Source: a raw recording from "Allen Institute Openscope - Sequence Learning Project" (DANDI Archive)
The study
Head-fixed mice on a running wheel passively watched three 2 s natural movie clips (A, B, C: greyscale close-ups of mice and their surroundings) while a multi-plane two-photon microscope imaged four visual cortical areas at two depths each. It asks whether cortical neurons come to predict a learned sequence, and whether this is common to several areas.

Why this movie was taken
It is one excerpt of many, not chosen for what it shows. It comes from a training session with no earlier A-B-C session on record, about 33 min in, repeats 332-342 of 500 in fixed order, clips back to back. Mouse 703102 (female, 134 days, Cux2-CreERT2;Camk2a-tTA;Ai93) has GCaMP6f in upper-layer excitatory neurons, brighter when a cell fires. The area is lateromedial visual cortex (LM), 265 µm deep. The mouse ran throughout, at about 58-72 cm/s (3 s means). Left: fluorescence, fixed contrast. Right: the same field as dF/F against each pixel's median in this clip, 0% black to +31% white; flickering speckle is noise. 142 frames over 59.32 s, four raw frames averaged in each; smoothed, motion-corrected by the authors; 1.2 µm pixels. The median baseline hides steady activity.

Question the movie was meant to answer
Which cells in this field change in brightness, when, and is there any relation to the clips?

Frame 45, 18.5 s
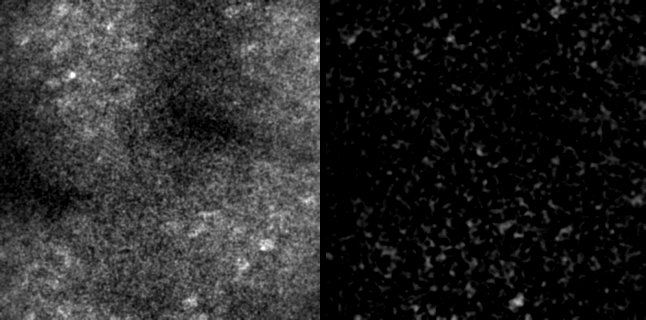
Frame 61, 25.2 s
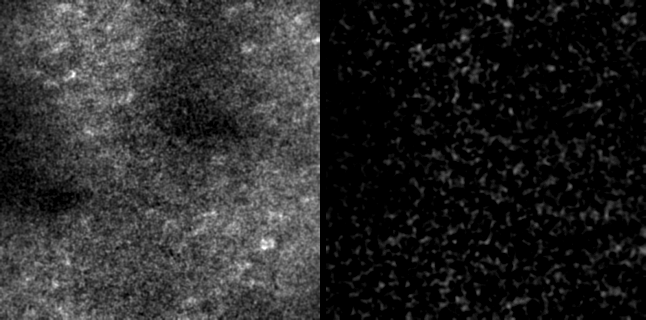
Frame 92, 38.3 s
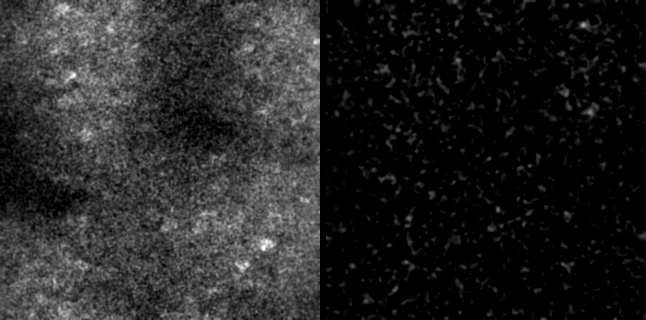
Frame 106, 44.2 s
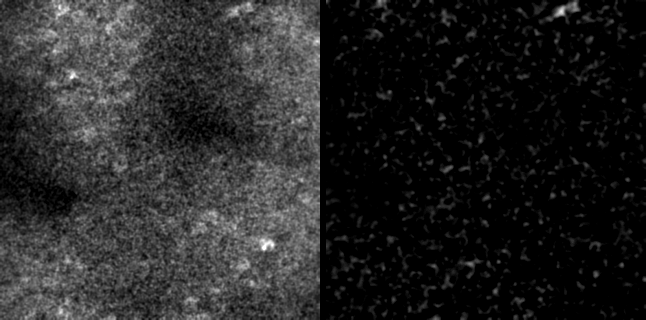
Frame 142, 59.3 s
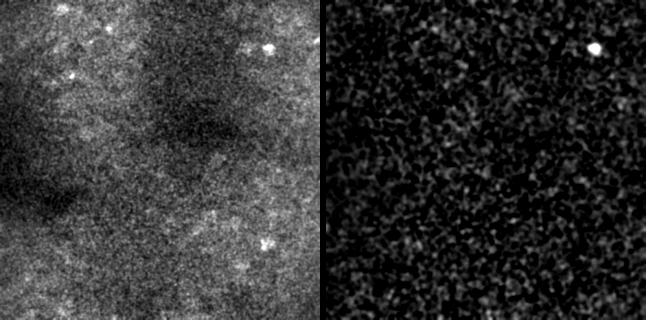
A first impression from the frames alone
A neuron bursts at one fixed phase, about 1 s into clip B, but from saturation to nothing across repeats. Seen in frames: the kymograph shows discrete bursts near 16.0, 27.8, 33.7 and 52 s, weak rises near 40 and 46 s, and little between them. All are about 1 s after a clip B onset, and neighbouring repeats go from saturated to absent under the same movie and steady fast running. Inference: the timing is stimulus-set while an unseen variable gates the gain. With fixed order, drive by B cannot be told from a learned expectation formed in A.

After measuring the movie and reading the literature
A visual neuron fires on cue, but unreliably
One neuron in a mouse's visual cortex lit up only about one second into a particular film clip, clearly on four of ten showings and weakly or not detectably on the rest, which is ordinary behaviour for cortical cells watching repeated films.

Missing first: the tests that would settle the cause (all 500 repeats, pupil and gaze, the same cell securely followed in shuffled order) cannot be run here. One result also goes against a purely private account: in one other mouse, locked sites vary together from cycle to cycle.

The cell is real and so is its timing. It lights up as a soma with a process. In 4 of 10 showings of B it responds clearly, in 2 marginally, in 4 not detectably; in 18 showings of A and C its window mean never exceeds 2.2%. All frames above 3.5 noise SD fall 0.8-1.8 s after B onset. Shuffling each cycle gives p = 1e-5, and folding at four wrong periods gives nothing. The burst starts at frame 38, and the two largest are clipped, so the spread is if anything understated. 'Nothing' means no large burst: an injected 20% transient is found 93% of the time, a 13% one only 38%.

Processing does not explain it. Shift is at most 0.3 px, a steady bright cell varies within 3.3%, surround was subtracted, and four-frame averaging can hide small events but not place them in B.

'Timing is stimulus-set' is supported, though in fixed order B cannot be separated from its place after A. 'An unseen variable gates the gain' is not shown. Size does not follow running, image match, repeat number, the neighbour, or population activity, but these are weak negatives at n = 10. It leans on whole-field evoked brightness (rho 0.56 with the cell's neighbourhood excluded, p 0.09). Low-count firing would be enough: about half an event a showing predicts 59% misses, near the 5 of 10 low windows. That is inference, fitted to the same data.

On-off, cycle-locked sites occur in all four fixed-order movies examined, 33 of 36 locked sites, from three mice, and in 0 of 11 active sites of the random-order movie. These are LM fields only. The random-order movie controls for cycle locking and does not test learning. Locked sites covary in one of four movies, so a shared gain may contribute in some mice.

The same cell was not re-found responding to B in two later sessions (0 of 8, 0 of 10), but depth, state and identity differ, so this says little.

This is known: natural-movie responses in mouse V1 are brief, precisely timed episodes of largely stochastic size (PMC8397750). Only the setting, LM with short looped clips, differs. No source paper was found. A sound but ordinary observation.

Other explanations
(1) A gain variable scales the response: about 20% as main cause. For: size against field evoked brightness rho 0.59, p 0.07, and 0.56, p 0.09 with the cell's neighbourhood excluded, uncorrected; in one other mouse, rec_16014764, locked sites covary over cycles (mean pair rho 0.30, null 95th percentile 0.07). Against: no covariation in the other three, including this movie (0.13 vs 0.36, only 3 sites; -0.16 vs 0.25; -0.02 vs 0.05). The covariation could also be slow drift. Gaze shift off the receptive field is a plausible private gate, untestable here. (2) Expectation formed in A: about 3%. Inseparable from B drive in fixed order; no rise before B onset. The registered position did not respond to B in random order (0 of 8), which could look like order dependence, but a week, 12 um, rest versus running and uncertain identity explain it as well. (3) Motion or depth: about 1%; shift at most 0.3 px, steady bright cell in the field varies within 3.3%, response is soma-shaped with a process. (4) Two overlapping cells in the ROI: about 5% (separate from the causes above); two lobes correlate 0.78 and respond on the same showings. (5) Spill-over from neuropil: about 1%; surround subtracted, and the field rises after every B including those with no cell response. (6) Chance clustering: rejected.

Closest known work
Nearest: PMC8397750 (Xia et al. 2021; opened, passages): V1 L2/3, awake head-fixed mice, repeated natural movie; brief episodes (about 0.6 s) precise in time, single-neuron responses 'largely stochastic' across trials, gain unstable across weeks. Same: precise timing, variable size. Differs: V1, GCaMP6s, 30 s clip with grey between, emphasis on weeks. Left as new: only the setting (LM, GCaMP6f, 2 s clips looped without gaps). PMC4534383 (Lin et al. 2015; opened, passages): shared multiplicative and additive gain plus private variability in V1. PMC8967903 (opened, passages): LM among areas; running raises reliability (drifting gratings); here running was steady. PMC10849505 (Knudstrup et al.; opened, passages): sequence learning and omission responses in V1 L2/3; bears on rival 2. PMC7018721 (abstract only): images represented by sparse, trial-variable V1 populations. PMC6948932 not available.

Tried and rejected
Motion, duplicates, display; depth proxies, running. Could processing make it? Four-frame averaging leaves no gaps at B but dilutes short transients by up to one 0.42 s bin, so it can hide small events (injection) yet not create B-locked ones; the median baseline could hide steady firing, but the trace was taken from the fluorescence panel and the pre-B level is flat (-3 to +1%); the 59 s excerpt shows 10 of 500 repeats and cannot speak for the rest. First phase test crashed and was replaced; that test gave tiny p to some single-event sites, so only sites with three or more events were counted. Following the cell to rec_16015740 (patch r 0.85 vs 0.50 runner-up) and rec_16015756 (0.51 vs 0.46, where two separate spots each fire once late in A) was not used as evidence on tuning. rec_16015006 was not opened. Not possible here: all 500 repeats, pupil, gaze, same cell in shuffled or omission blocks.

